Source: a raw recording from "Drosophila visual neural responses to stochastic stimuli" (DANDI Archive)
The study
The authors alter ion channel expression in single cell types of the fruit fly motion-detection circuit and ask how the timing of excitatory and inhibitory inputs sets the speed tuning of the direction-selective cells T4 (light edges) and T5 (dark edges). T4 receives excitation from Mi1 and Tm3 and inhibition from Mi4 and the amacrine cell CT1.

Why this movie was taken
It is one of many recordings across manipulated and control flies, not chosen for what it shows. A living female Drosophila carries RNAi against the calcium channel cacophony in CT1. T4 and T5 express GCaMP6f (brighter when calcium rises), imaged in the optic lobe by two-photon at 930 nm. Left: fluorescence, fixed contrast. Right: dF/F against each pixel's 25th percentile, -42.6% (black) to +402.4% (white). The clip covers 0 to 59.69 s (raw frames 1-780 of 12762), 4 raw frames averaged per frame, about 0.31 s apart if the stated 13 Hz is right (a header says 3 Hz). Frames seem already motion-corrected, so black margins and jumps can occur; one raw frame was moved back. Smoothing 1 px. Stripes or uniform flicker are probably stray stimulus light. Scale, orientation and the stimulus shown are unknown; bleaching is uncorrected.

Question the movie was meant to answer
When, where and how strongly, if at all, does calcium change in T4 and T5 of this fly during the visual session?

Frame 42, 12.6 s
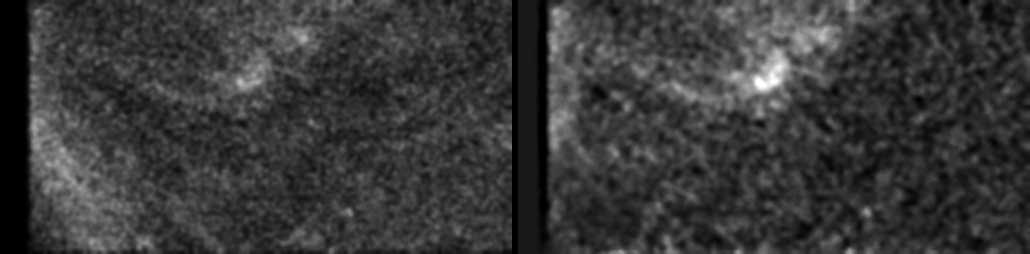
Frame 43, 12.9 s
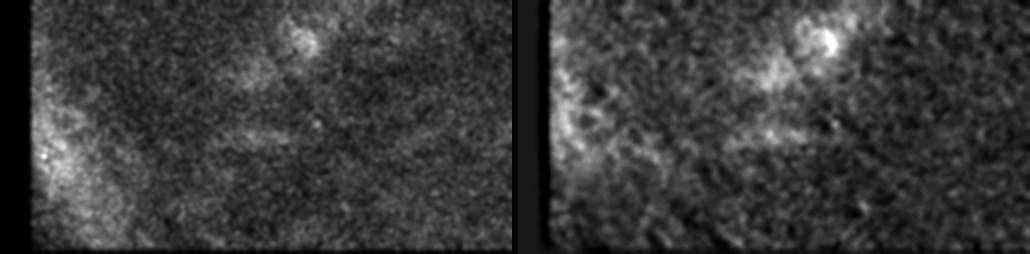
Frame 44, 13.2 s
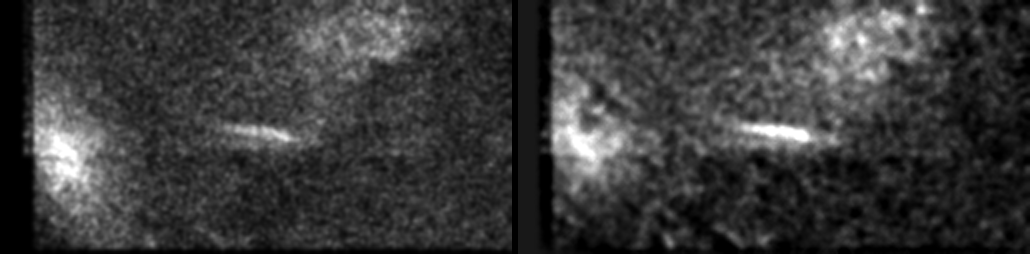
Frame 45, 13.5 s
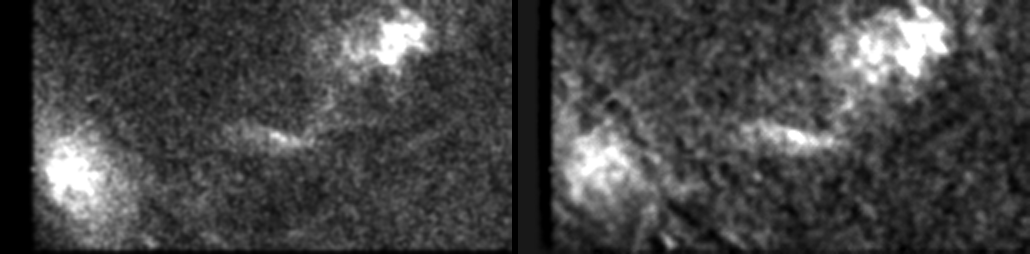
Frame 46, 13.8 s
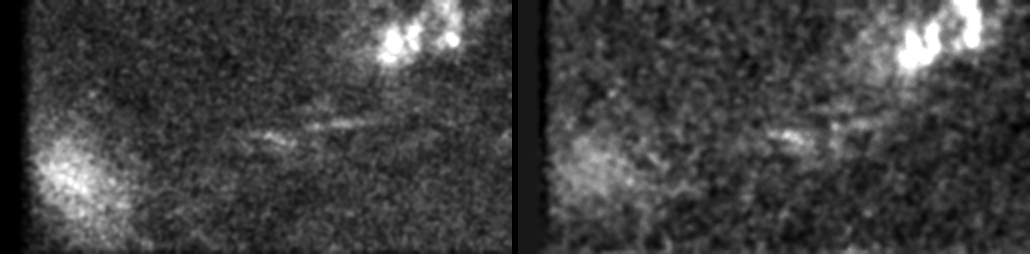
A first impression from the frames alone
A further travelling wave runs along the image margin and also reverses. Seen: dF/F in the marginal strip starts well above the dense patch at 12.6 s, moves toward it at 12.9-13.2 s and is centred in the dense patch by 13.5-13.8 s. In the third response the gain starts diffusely in the dense patch at 33.5 s, then shifts up the strip at 33.8 and 34.2 s. The notes regard the dense patch as one block and the margin glow as partly a registration artefact. A static edge artefact is present (thin straight line from about 23 s), but a broader glow moves beside it and changes direction with the other waves. Inference: the strip and the dense patch form a third retinotopic representation, oriented across the other two.

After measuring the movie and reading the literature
Calcium wave along the margin retraces T4's map
In this one fly, a band of calcium activity sweeps along the left edge of the picture and, about 20 seconds later, sweeps back, as expected if light edges crossed the eye in opposite directions over the orderly map of T4 motion-detecting cells.

Limits first. The stimulus, its direction and the neuropil are not recorded; the clip holds one sweep per direction; and none of three control flies shows the margin reversal, though their framing is poor for it.

T4 cells gather inputs on dendrites in the deepest medulla layer and send axons to the lobula plate, keeping neighbours together. A light edge crossing the eye should activate the dendrites in sequence, and the opposite sweep should reverse the sequence. In this fly, 2 of 2 strong light-type events fit that.

The first reader's description is right. After realignment and border masking, the centre of activity moves from y 28 to 84 in frames 41-46 and from 78 to 12 in frames 110-114. Latency orders with position at rho +1.00 and -0.97, while 95 quiet windows never exceed 0.77 in size.

Stored frames slip sideways by up to 6 px in the first event but by at most 1 px in the second. The order is the same with and without realignment; it is weakest, -0.81, in the innermost columns for the second sweep. Averaging four raw frames could blur a front but not reverse it.

The margin reverses in step with the clump band and the thin line. The dense patch gives 34 and 8 SD in inferred light windows and below 1 SD in inferred dark windows, when the clump band still responds. The upper strip does show 4.8 SD in the first dark window, without ordered movement, perhaps from fibres or haze. Together with the right-angle position of the medulla and the ordered T4 projection (PMC6797552), this favours T4 dendrites, with the line and clumps as axons and terminals of T4. That identity is inferred. An independent third map is not shown; a further compartment of one T4 map is enough.

Other flies: the reversal is clear in 1 of 5 movies, another CT1-RNAi fly; a third CT1-RNAi fly shows only the second sweep in order. Bright events share timing in 5 of 6 movies; the sixth runs about 8 frames early in the first event. This points to the stimulus rather than to CT1 RNAi, but a genotype-specific margin wave is not formally excluded.

The nearest paper opened, PMC8769539, maps T4/T5 terminals retinotopically with moving edges; PMC5737883 images T4 dendrites. The source paper could not be opened, and its abstract does not mention the wave. This is a real but ordinary consequence of known wiring, useful mainly as a sign that the field probably includes medulla and that registration slips during the strongest response.

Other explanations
(1) Registration or border artefact as the cause of the motion, under 3%. For: up to 6 px misplacement in event 1. Against: event 2 has at most 1 px; same order with and without re-registration in three column windows.
(2) Stray stimulus light, under 2%. For: global offset changes near these times. Against: local and structure-bound; order remains after offset subtraction.
(3) Axons or out-of-focus glow in the upper strip rather than dendrites there, about 10%. For: thin lines meet the margin near y 10-20 in frames 111-114; weak dark response there. Against: order persists for y >= 22.
(4) Another neuropil, such as lobula with T5 dendrites, about 6%. For: no label. Against: patch dark response 0.8 and 0.0 SD.
(5) A wave specific to CT1 RNAi or spontaneous, about 4%. For: the margin reversal was seen only in CT1-RNAi flies (2 of 3; 0 of 3 controls). Against: bright events share timing across genotypes in 5 of 6 movies, the sixth (rec_15982306) being about 8 frames earlier in the first event, and clump bands in controls rec_15982785 and rec_15983202 visibly sweep both ways (by eye, not measured).

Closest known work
Nearest: PMC8769539 (passages read). T4/T5 terminals imaged with GCaMP6f to moving ON and OFF edges; the terminals form a retinotopic map in the lobula plate. Same: cells, indicator, probable stimulus class. Differs: terminals not medulla; receptive fields per cell, not a travelling front.
PMC6797552 (passages read): EM of the second optic chiasm; T4 links medulla to lobula plate in order, neuropils at right angles. Differs: no activity.
PMC5737883 (passages read): direction-selective T4c dendrites imaged in the medulla. Differs: one subtype, no travelling front in the passages seen.
PMC5047565 (passages read): topographic activation of T4/T5 terminals by gratings. Differs: terminals only.
PMC12488493 (abstract in search only).
What is left as new: only an example of the ordered front in a probable dendritic layer, with no new principle.

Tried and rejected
Registration artefact: rejected with and without realignment. Averaging: four raw frames make one shown frame, which blurs a front along its path but cannot make two opposite orders; raw frames were not available. Excerpting: the clip is 780 of 12762 raw frames, so only one sweep per direction is seen and repeatability inside this fly is untested. dF/F display: not the cause, since the order is found in the fluorescence panel with my own baseline. Stray light: rejected. Ordered dark sweep in the strip: not found (-0.46, -0.20). Reversal in control flies: looked for in 3 of 3, not found. My earlier statements that all movies share exact timing and that two controls lack any comparable layer were too strong and are corrected here.

